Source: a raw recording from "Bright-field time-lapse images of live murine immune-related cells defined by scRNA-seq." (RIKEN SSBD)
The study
The depositors filmed single live mouse cells, isolated each with an automated cell picker and profiled it by single-cell RNA sequencing, which gave its type. One set covers three cell lines (T cell, leukemia, hematopoietic progenitor); the other covers primary blood CD4+ T, CD8+ T and B cells.

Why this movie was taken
It is one of many recordings in a collection pairing label-free movies with sequencing-defined cell types; it was not chosen for any event and may be uneventful. It shows one cell typed as leukemia line, from the three-line set, apparently imaged as a mixture (inferred from the file name). Greyscale transmitted light, Nikon Ti2-E, 20x objective, one focal plane; brightness is optical contrast and depends on focus, not a reporter. 30 frames, 1 min apart, 0 to 29 min. The field is 32 x 32 µm, enlarged 4x from 100 x 100 pixels (0.08 µm per pixel as shown), with fixed contrast and no averaging. The crop appears re-centred on the cell in each frame (inferred), so travel cannot be read and surroundings may shift. No treatment or control is recorded; medium, temperature and substrate are unknown.

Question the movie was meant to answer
No specific question is recorded; what can be seen of the cell's outline, size, surface and internal texture over 29 min, and does any of it change?

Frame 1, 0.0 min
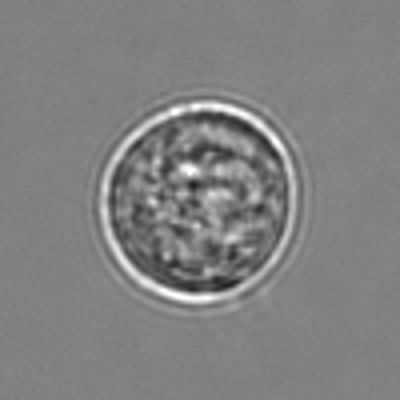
The leukemia cell is a mouse blood-lineage line cell, whose relatives in culture generally grow in suspension and divide without needing to grip a surface. Its parts are a plasma membrane backed by a contractile actomyosin cortex, a cytoplasm packed with mitochondria, vesicles and other organelles, and a nucleus that in such blasts usually fills much of the cell. Cortical tension normally rounds a non-adherent cell, while ion pumping holds its volume steady. The recording can test whether that rounded, osmotically stable state persists for half an hour, or whether the cell blebs, polarizes, swells or divides; the sequencing supplies its identity.

At the start the cell is a nearly perfect sphere about 15 µm across, with no pseudopod, uropod, bleb or furrow, so cortical tension appears to be balanced all round and the membrane is probably intact. Its interior is densely granular, with one strongly refractile spot off centre that could be a vesicle, lipid droplet or organelle cluster. No nuclear boundary can be made out with confidence, since overlapping structures in one focal plane hide it. Roundness would also suit a mitotic cell, but no metaphase plate is evident, so an ordinary resting suspension state is the simpler reading.

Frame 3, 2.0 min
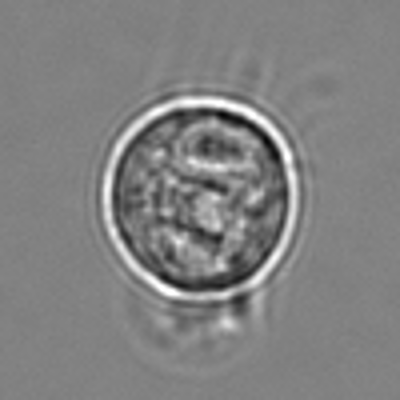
The leukemia cell breaks its spherical symmetry within a minute, putting out material at one pole while its body stays about 15 µm across. At 1 min the rim is interrupted there, and a faint, ruffled projection reaches roughly 6 µm outward. By 2 min it is about twice as wide but no longer, a blurred fan lying partly out of focus, and the rim looks continuous again. The earlier resting-state reading therefore no longer fits the surface.

A thin sheet driven by actin polymerization and spreading above or below the focal plane would suit this. A bleb, where pressure pushes membrane off a weakened cortex, or cytoplasm leaking through a rupture remain possible; the steady body size argues against a large leak. Faint streaks at the opposite pole may be further thin extensions or drifting material.

Inside, a pale rounded patch and an oval domain become more distinct. Organelles may have rearranged, but the thicker rim suggests focus also shifted.

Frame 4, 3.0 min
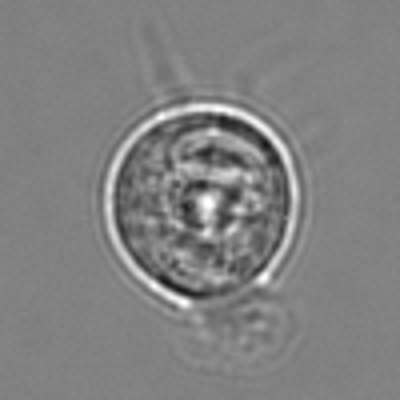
The leukemia cell keeps remodelling its protrusion rather than simply extending it. The projection still reaches about 6 µm and spans roughly 11 µm, but has shifted a few micrometres around the cell edge and now shows a smooth, rounded margin with a granular lobe. At its base the bright rim is open again over about 6 µm, which would suit a thin region continuous with the cell body, although the opening could be optical.

Actin probably assembles at one flank while the other retracts, swinging a thin lamella sideways. The rounded lobe keeps a bleb, or a mixture of both, possible. The bounded edge and steady 15 µm body make leakage less likely.

On the opposite side, a tapered extension about 6 µm long appears attached to the rim, supporting a cell-surface process over drifting material. It could be a membrane fold or a retracting tail, so migration polarity remains unproven.

The central bright spot may reflect organelle movement or focus.

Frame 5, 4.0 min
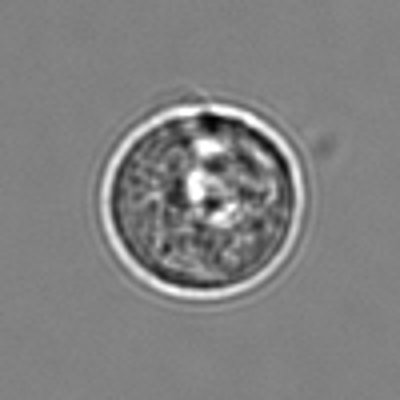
The leukemia cell has returned to a nearly closed sphere: within a minute the broad projection and the opposing tapered process both disappear from view, and the rim is continuous where it was interrupted. If the cell withdrew them, it pulled in about 6 µm in under a minute, probably by disassembling actin while myosin contracted the cortex. That speed suits a transient lamella or a bleb, so it does not decide between them. The projections could instead have rolled or moved out of focus, or detached.

The body measures roughly 15 to 15.5 µm, so no clear swelling or shrinkage accompanies the loss, and lasting leakage becomes less likely still. A slight fold, about 1 to 2 µm high, remains near the base of the former tapered process and may be its remnant.

Inside, three strongly refractile patches replace the central spot. Such wholesale change probably reflects cell rotation or refocusing as well as organelle movement.

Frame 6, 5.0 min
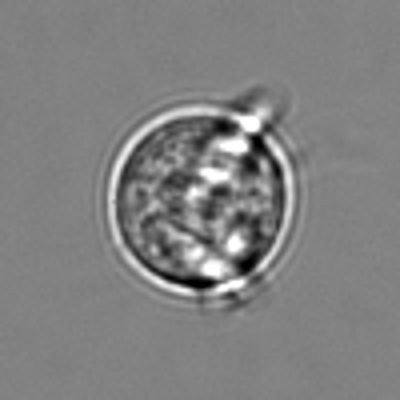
The leukemia cell resumes pushing out its surface, so the closed sphere at 4 min was a brief pause or a different view rather than a lasting return to rest. A compact knob now projects about 3 µm from the rim, with a strongly refractile base, and a lower, ruffled bulge about 4 to 5 µm wide appears roughly 130° away. The knob may have grown from the earlier fold if the cell also turned.

Two active sites at once would suit a cortex where actin assembly or local weakening flares repeatedly without settling on one front. The knob's shape is compatible with a bleb or a folded ruffle.

Refractile patches now lie inside near both sites. They could be organelles gathering there, or ruffles on the cell's upper or lower face seen through the body. The body measures about 14 to 15 µm, slightly smaller than before, but focus or rotation could account for that, so volume loss is unproven.

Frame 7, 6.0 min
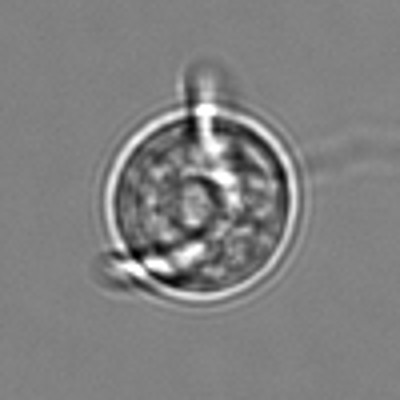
The leukemia cell carries two larger surface projections, which have probably been rebuilt at new sites: one is a stubby, blunt lobe about 4 µm long and wide, the other a rounded lobe reaching about 3 µm. They stand about 130° apart, as the two projections did at 5 min, but the gap now opens on the opposite flank. To carry both along, the cell would have had to make nearly a half turn in a minute, or flip over. A wavy streak beyond the rim, already faint at 5 min, stays at the same flank, which argues against a half turn in the plane, although its attachment is uncertain.

Refractile patches run inward from both lobes across the rim, favouring ridges or folds on the upper or lower face over gathered organelles. Actin-supported ruffles would suit this better than simple blebs.

A pale oval ringed by darker material, about 3 to 4 µm across, is now clear centrally; it could be a vacuole or a nucleolus. The body is about 14.7 µm across, still slightly narrower than the 15.2 µm of the first minutes, perhaps because material sits in the folds or because focus differs.

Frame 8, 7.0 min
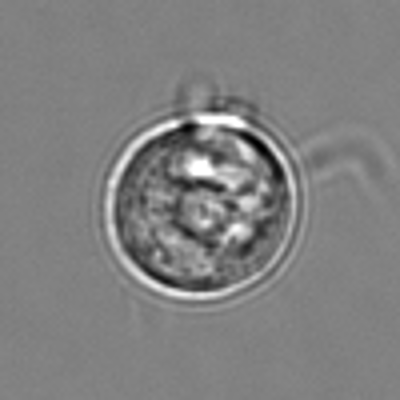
The leukemia cell loses one of its two lobes from view while keeping the other near the same site, so its surface is still being remodelled. The remaining lobe is fainter and about 3 to 3.5 µm long, with a small second bump beside it. The rim at their base is flattened and strongly refractile over about 4 µm, as if the membrane were folding there. Myosin-driven contraction could have drawn the other lobe in, but the cell may also have tilted and carried it out of focus. Faint streaks beyond the rim near the lost lobe allow for that.

The wavy streak noted at 6 min now arches, yet still meets the cell margin at nearly the same place. This favours a flexible, attached process, perhaps a thin membrane fold or tether, over drifting debris.

The central oval persists but looks coarser inside, weakening a simple fluid-filled vacuole. The body is about 14.5 µm across, so there is no sign of swelling; if anything it remains narrower than at the start.

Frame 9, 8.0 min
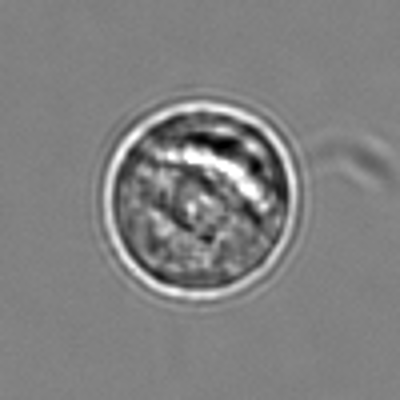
The leukemia cell regains a smooth, continuous outline while its surface folds probably consolidate into one ridge across its upper or lower face. Both bumps and the flattened rim at their base are gone. A curved, strongly refractile band about 10 µm long and 1 to 1.5 µm wide now runs 3 to 4 µm inside that edge, where separate patches lay a minute ago. Its paired dark margin suits a steep membrane fold, perhaps an actin-supported ruffle, better than scattered organelles.

Ruffles may have merged as the lobe retracted, or the cell may have rolled and brought the lobe's base over its face. The central oval and the dark lines flanking it keep roughly their places, so a large turn within the plane is unlikely, though a small tilt is not excluded. The 4 min closure may likewise have hidden folds rather than marked a quiet surface.

The arched streak persists at the same flank, but its join to the rim is fainter, so attachment is less certain. The body is about 15 µm across, close to its starting width and showing rounding without clear swelling.

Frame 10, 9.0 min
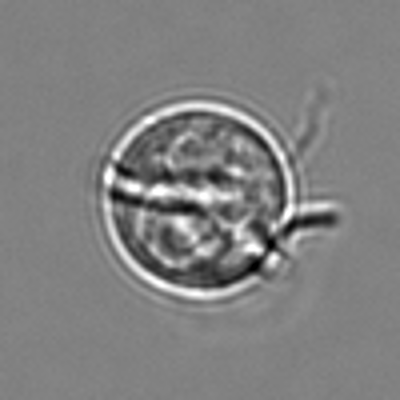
The leukemia cell throws its surface into sharp folds again, so the smooth outline at 8 min was only transient. A narrow blade now juts about 4 µm from the rim, beside a small knob. The rim is broken over about 5 µm between them, and a faint arc outside it may be the out-of-focus margin of a thin sheet. Rigid-looking, thin edges suit actin-supported ruffles seen edge-on better than rounded, pressure-driven blebs.

The ridge is still about 11 µm long but now runs nearly straight across the cell to the opposite rim, supporting a fold on the cell face. The cell may have rolled, carrying this fold with it, or assembled a new one. No indentation or elongation accompanies it, so it is not a cleavage furrow.

The faint streak has swung upright while its base stays near the same flank, strengthening attachment. A ringed structure now lies off centre and may be the former central oval. The body remains about 15 µm.

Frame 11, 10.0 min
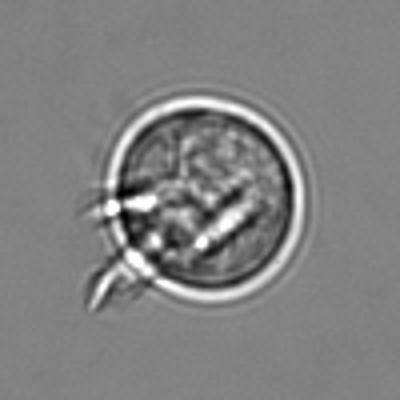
The leukemia cell now carries all its visible edge projections in one sector, leaving the rest of its margin smooth. A curved blade about 4 to 5 µm long juts from the rim, with a shorter spike roughly 5 µm away; the spike continues inward as a strongly refractile wedge, as a membrane fold crossing the edge would. The blade at 9 min stood nearly 130° away, with a neighbour at similar spacing, so a large turn might seem to link them. The ringed structure, though partly crossed by new folds, stays on the same side of the cell in nearly the same orientation. A turn of that size is therefore unlikely, and the cell has probably withdrawn one blade and built another within a minute.

The long ridge is gone from its former line; a straight segment about 6 µm long, set at a different angle and not reaching the rim, lies farther inside. The faint streak is gone too. Actin-supported folds were therefore probably rebuilt over a body that stayed nearly still. Clustered folds could mark early polarity, but one frame cannot show that it persists. The body remains about 15 µm.

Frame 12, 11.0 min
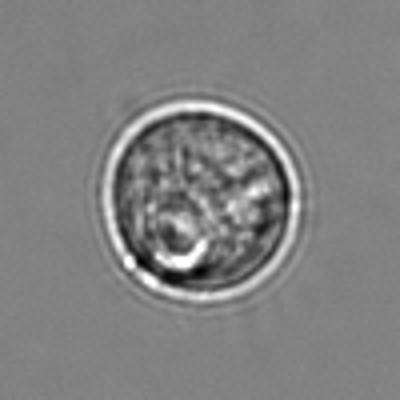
The leukemia cell loses its blade and spike from the edge within a minute and closes to a smooth outline for the third time, so the clustered folds at 10 min now look less like a lasting polarized front. Two strongly refractile spots on the rim remain close to the blade's former base, and just inside lies a new crescent, about 5 µm long and 1 µm thick, with a dark outer margin. The blade probably folded back over the upper or lower face, as ruffles can in other cells. A roll is less likely, because the rounded structure beside the crescent keeps the place and orientation it had at 9 min. The band at 8 min also appeared as an edge lobe vanished, which supports relocation over complete withdrawal.

The crescent cups this rounded domain, about 3 to 4 µm across. Because the domain was there before the crescent, it is more likely an internal organelle lying under a fold than a macropinocytic cup forming now, and no sealed vesicle is evident. The straight segment has broken into weaker patches, through flattening or defocus. The body remains about 15 µm.

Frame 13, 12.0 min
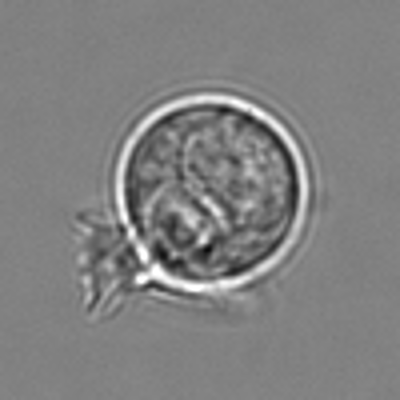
The leukemia cell reopens its surface at the same place, throwing out a ruffled fan about 8 µm wide where two refractile spots marked the rim at 11 min. Most of it reaches 4 to 5 µm, its longest rib about 6.5 µm, and a low skirt runs from its base along the rim for several micrometres. That sector also held the 10 min blade, so the 11 min note dismissed a lasting active side too readily. Pointed ribs and a jagged margin favour a folded sheet stiffened by actin bundles over a smooth, pressure-driven bleb.

The crescent shrinks to a small patch as the fan appears. Its membrane probably unfolded or swung outward, supporting relocation between face and edge, although fresh actin assembly could contribute. The rounded domain stays near the fan's base, so a large roll is unlikely and an internal organelle gains support.

With the bold folds gone, a thin, straight ridge about 3 µm long stands out beside the domain, roughly at right angles to the 10 min segment and so a different structure. A long, thin curved boundary also crosses the interior, perhaps a nuclear edge. The body remains about 15 µm.

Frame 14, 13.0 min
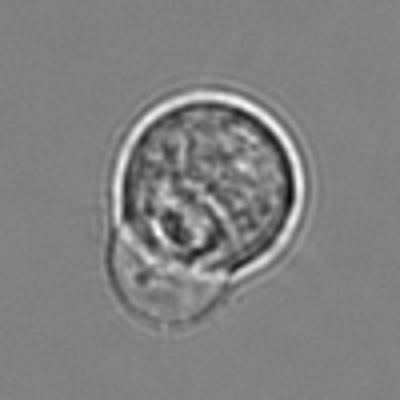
The leukemia cell replaces its ribbed fan with one broad, smooth lobe in the same sector, about 9 to 10 µm wide at the base and 6 µm deep. The lobe also takes in the stretch of rim where the skirt lay a minute earlier. Its rounded, bounded margin and pale, nearly granule-free interior suit a bleb: pressure pushes fluid cytoplasm under membrane detached from a weakened cortex, while organelles stay behind. The ruffles at 12 min may have supplied slack membrane; in other cells, unfolding membrane invaginations can feed bleb growth [PMC13213987]. The refractile line nearly straight across its base could be the old cortex.

The thin central ridge and rounded domain keep their places, so this is real reshaping rather than a roll. The body narrows to about 14.5 µm, from about 15 µm, and is flattened toward the lobe, consistent with cytoplasm moving into it rather than net swelling or leakage. Earlier notes therefore set blebbing aside too firmly; folding and blebbing may alternate. A thin actin-driven lamella with a smooth front remains possible, since the lobe's thickness is unknown.

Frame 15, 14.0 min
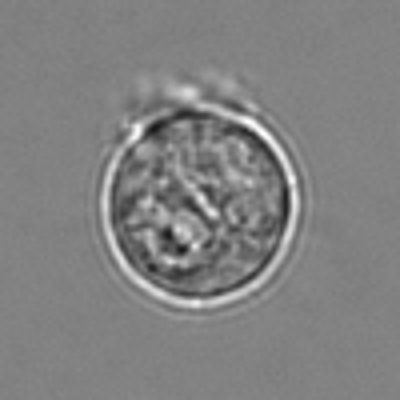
The leukemia cell takes its broad lobe back into the body within a minute and becomes round again, while new ruffled membrane appears nearly opposite. The thin central ridge and the rounded domain keep their arrangement, so a roll is unlikely to have hidden the lobe; about 5 to 6 µm of real withdrawal fits better. In other cells a bleb swells for roughly 10 to 30 s and is then drawn back over 1 to 2 min by a cortex rebuilt inside it [PMC4632591]. That probably happened here, at the quick end of this range, though a collapsing lamella could be as fast.

The refractile base line is gone, and 3 to 4 µm of granular cytoplasm now separates the domain from the rim, against about 1 µm before. The flattened side has refilled and the body has widened from about 14.5 to 15.4 µm, as if fluid returned with the lobe. That is near its width before the lobe formed, so it gives no clear sign of net swelling or leakage.

The new projections, blurred and about 3 µm high, span roughly 11 µm. Activity has probably switched sides, weakening the idea of a stable front.

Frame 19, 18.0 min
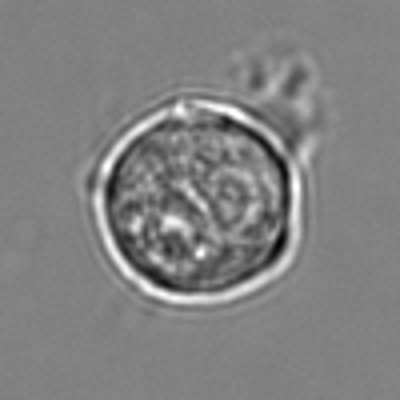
The leukemia cell keeps moving its protrusive activity around its edge while its interior holds its arrangement. Ruffles fade from one side and appear nearly opposite by 15 min. At 16 min a straight, tapering process, about 8 µm long, juts from a notched, refractile base elsewhere. It is gone by 17 min, when only low stubs and a doubled stretch of rim remain, and by 18 min a blurred, frilled projection reaches 5 to 6 µm from roughly the process's sector. The thin process suits an actin-stiffened spike or a sheet seen edge-on better than a bleb. The frill may be a similar sheet seen more face-on, so one site probably reactivated.

The thin central ridge and the rounded domain persist in nearly the same orientation, so tumbling cannot explain these switches. Such steadiness sets this ridge apart from the short-lived bands of 8 to 10 min; a nuclear groove is possible. On the ridge's other side, a ringed domain is clear at 18 min, and the two domains could be lobes of a grooved nucleus, though focus may contribute.

By 18 min, the body's slightly faceted outline suggests uneven cortical tension, without clear swelling at about 15.7 µm.

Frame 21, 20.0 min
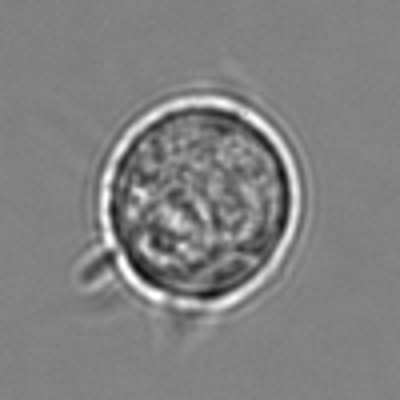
The leukemia cell switches sides again. By 19 min the blurred frill is gone, and a ruffled fan about 5 µm long has opened roughly 140° away, where the rim breaks and cytoplasm appears notched inward. By 20 min that gap has closed and the fan is only a faint skirt, while a blunt finger about 3.5 µm long juts about 50° farther round. Fan and finger differ in form and coexist, so a second site probably formed as the first was withdrawn or tilted out of focus.

The interior turns only 10 to 20° in two minutes, too little to carry projections this far. Short-lived, competing actin assembly sites, each lasting a minute or two, would fit better than one stable front.

The ringed domain beside the ridge fades at 19 min but is still recognisable in nearly the same place at 20 min, so it is probably a real structure passing in and out of focus. A new arched line inside the rim near the fan's base may be a surface fold or nuclear edge.

The faceted outline has smoothed by 19 min; at 20 min the body is slightly oval, about 1.2 µm longer toward the skirt, as if cortical tension were still uneven.

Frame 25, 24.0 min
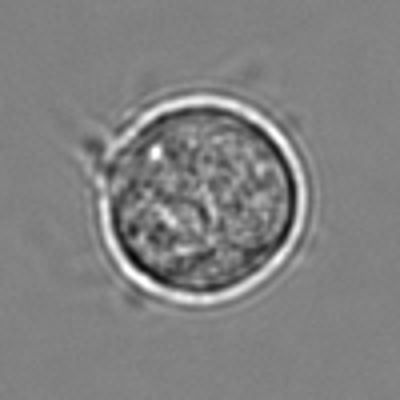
The leukemia cell keeps shifting its protrusions among sites while its deeper structures stay in place. At 21 min a blurred ruffle about 10 µm wide and 3 µm high opens far from the previous finger. By 22 min it has gone, and splayed spikes 4 to 5 µm long rise near the finger's former site, favouring local reactivation. Their fine, branching form suits actin bundles or sharply folded sheets, not blebs. The rim looks smooth at 23 min, though faint streaks on several sides may be out-of-focus processes. By 24 min a frayed projection meets a locally flattened rim about 65° from the spikes.

At 22 min the domain that has lain on one side of the central ridge since 11 min is sharply ringed, about 6 µm across, with a refractile bar inside. The other ring, seen across the ridge at 18 min, is no longer recognisable. One lasting domain beside a groove-like ridge would suit a nuclear lobe, but no marker shows it.

A refractile granule appears to move 2 to 3 µm along the periphery relative to this domain, perhaps by cytoskeletal transport. The body is about 15.4 to 15.9 µm across, near its widest.

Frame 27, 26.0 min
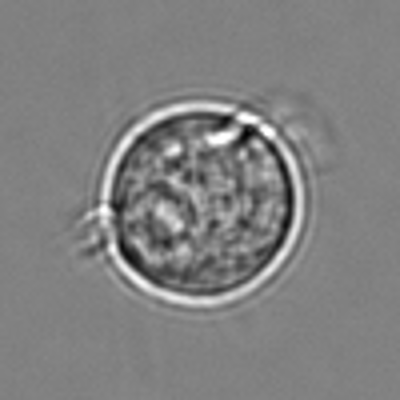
The leukemia cell now probably holds two active membrane sites on nearly opposite sides, after passing through one of its smooth-edged moments. By 25 min the frayed projection has gone and its flattened rim has rounded out, as if local cortical tension had evened out. A strongly refractile wedge instead runs about 4 µm inward from a third part of the margin. It vanishes within a minute without constricting the body, so it suits a transient surface fold rather than a cleavage furrow.

By 26 min, spikes 3 to 4 µm long stand near where faint streaks lay a minute earlier; these may have been the same processes out of focus. About 145° away, a short refractile fold meets a distorted rim, and a faint arc outside suggests the edge of a thin sheet or bleb about 8 µm wide.

The ringed domain and its bar keep their position and orientation, so rotation cannot link these sites; actin assembly or cortical weakening probably flares locally. The nearby granule shifts only about 1.5 µm, and body size stays stable.

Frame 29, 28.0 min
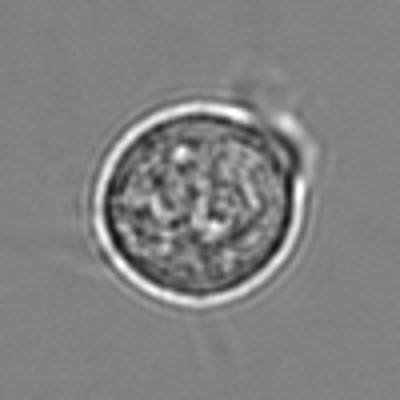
The leukemia cell reworks one sector of its surface for at least two minutes while its opposite side quiets. Where a fold met the rim at 26 min, a small lobe stands outside a closed margin at 27 min. By 28 min the rim has opened over about 6 µm beside it, and a low bulge rises 1 to 1.5 µm, with a blurred projection reaching about 4 µm. A pale crescent between doubled dark lines at the bulge suits a shallow bleb lifting off its old cortex; the blurred projection could be an actin-supported sheet, so both processes may share the site. The opposite spikes soften into a faint frill, then a streak, probably by retracting or tilting out of focus.

The ringed domain and bar, still clear at 27 min, break into short curved pieces by 28 min, although the nearby granule moves less than 1 µm. That argues against a large roll but leaves refocusing or organelle movement possible, so the nuclear-lobe reading weakens. The body remains near 15 to 16 µm, giving no sign of leakage.

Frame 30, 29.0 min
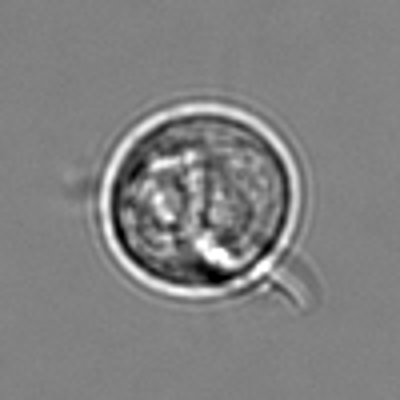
The leukemia cell ends the recording still moving its membrane activity around its edge. The bulge and blurred projection of 28 min have gone and the rim there has closed, as if cortex rebuilt beneath a bleb. About 75° away, a curved process 4 to 5 µm long now juts out, with a faint arc beside it that may bound a thin sheet. Its base continues inward as a strongly refractile, dark-edged band about 5 µm long, favouring an actin-supported fold running from edge to cell face.

The central ridge and neighbouring bar keep their arrangement but have turned together by about 35° since 18 min, a slow drift that cannot carry projections from side to side within a minute. The bar and ridge are sharp again, so the fragmentation at 28 min was probably focus and should not have weakened the nuclear-lobe reading. A second short bar near the peripheral granule remains unexplained.

The body is about 0.7 µm narrower, at 15.0 µm; it was also narrow at 5 to 7 min, when bold folds crossed it, so material held in folds or a change of focus could explain this. Across 29 min, the movie shows restless surface remodelling without division, lasting polarity or a measurable change in volume.

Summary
The leukemia cell behaves as a tense sphere whose membrane is repeatedly pushed out and taken back. Myosin tension in the cortex probably rounds the body, while local actin assembly extends sheets or spikes, and local cortical weakening lets pressure raise blebs. No marker identifies these molecules. The smooth sphere at 0 min gained a projection by 1 min. Two lobes stood at its edge at 6 min, and at 11 min the rim was closed, with a refractile crescent just inside. A ruffled fan at 12 min gave way to a smooth, pale lobe at 13 min as the body narrowed to about 14.5 µm; by 14 min the lobe was withdrawn and the body was 15.4 µm across again. From 15 min, fans, spikes and frills appeared on changing sides, mostly for a minute or two. From 9 min on, internal landmarks kept their arrangement and drifted slowly, turning by only about 35° in all, so rolling cannot explain the switches. Some tilting remains possible between 3 and 9 min. A curved process still projected at 29 min. The cell showed no division, lasting polarity or evident rupture.

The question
The movie answers this partly. The outline and surface clearly change: the cell is smooth at 0, 8 and 11 min, lobed at 6 and 13 min, frilled at 18 min and carries a curved process at 29 min. Body diameter varies modestly: about 15.2 µm at first, 14.3 to 15.0 µm from 5 to 9 min, 15.4 to 15.9 µm from 14 to 28 min and 15.0 µm at the end. It tends to be narrower when bold folds cross the body, and narrows again as the 13 min lobe fills, so material may move between body and protrusions; one plane gives diameter, not volume, and focus could contribute. The faceting at 18 min and flattening at 13 min are temporary. Internal texture changes too, from diffuse granularity at 0 min to bold, short-lived bands at 4 to 11 min. A rounded domain then persists from 9 min and a thin ridge beside it from 12 min; focus and overlying folds prevent firm naming of organelles. Travel cannot be read. Of three other cells of this line, two also put out thin sheets and bold folds while bending out of round, and one mainly undulated, so activity of this kind recurs but varies.

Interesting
1. The fan at 12 min becomes a smooth lobe at 13 min, in the same sector. Ruffles may store membrane that a bleb then unfolds; in other cells, unfolding membrane invaginations can feed blebs [PMC13213987]. I am moderately sure of the shape change, but unsure of the mechanism. Filming every second with membrane and F-actin reporters, with and without myosin or Arp2/3 inhibition, would test it.

2. Active sites move around the edge, often by 140° or so in a minute, while the interior turns by roughly 10° or less. Competing, short-lived actin sites without a stable front could cause this, perhaps because the cell lacks adhesion or a guiding cue. In crawling neutrophil-like HL-60 cells, protrusions are thin, free-standing sheets [PMC5614560], which would look like fans face-on and spikes edge-on. I am fairly sure that sites change, but less sure why. Volumetric imaging on adhesive and non-adhesive surfaces, with and without a chemokine gradient, would test it.

3. Refractile bands run inward from edge projections at 6 and 29 min, and probably are folds on the cell's upper or lower face. The 11 min crescent cups a rounded domain, but that domain was already there at 9 min and persists, so a nuclear lobe or other organelle is likelier than a macropinocytic cup, and no sealed vesicle was seen. I have low confidence in its identity. A nuclear dye with three-dimensional membrane imaging would separate folds from nuclear grooves, and fluorescent dextran would test uptake.

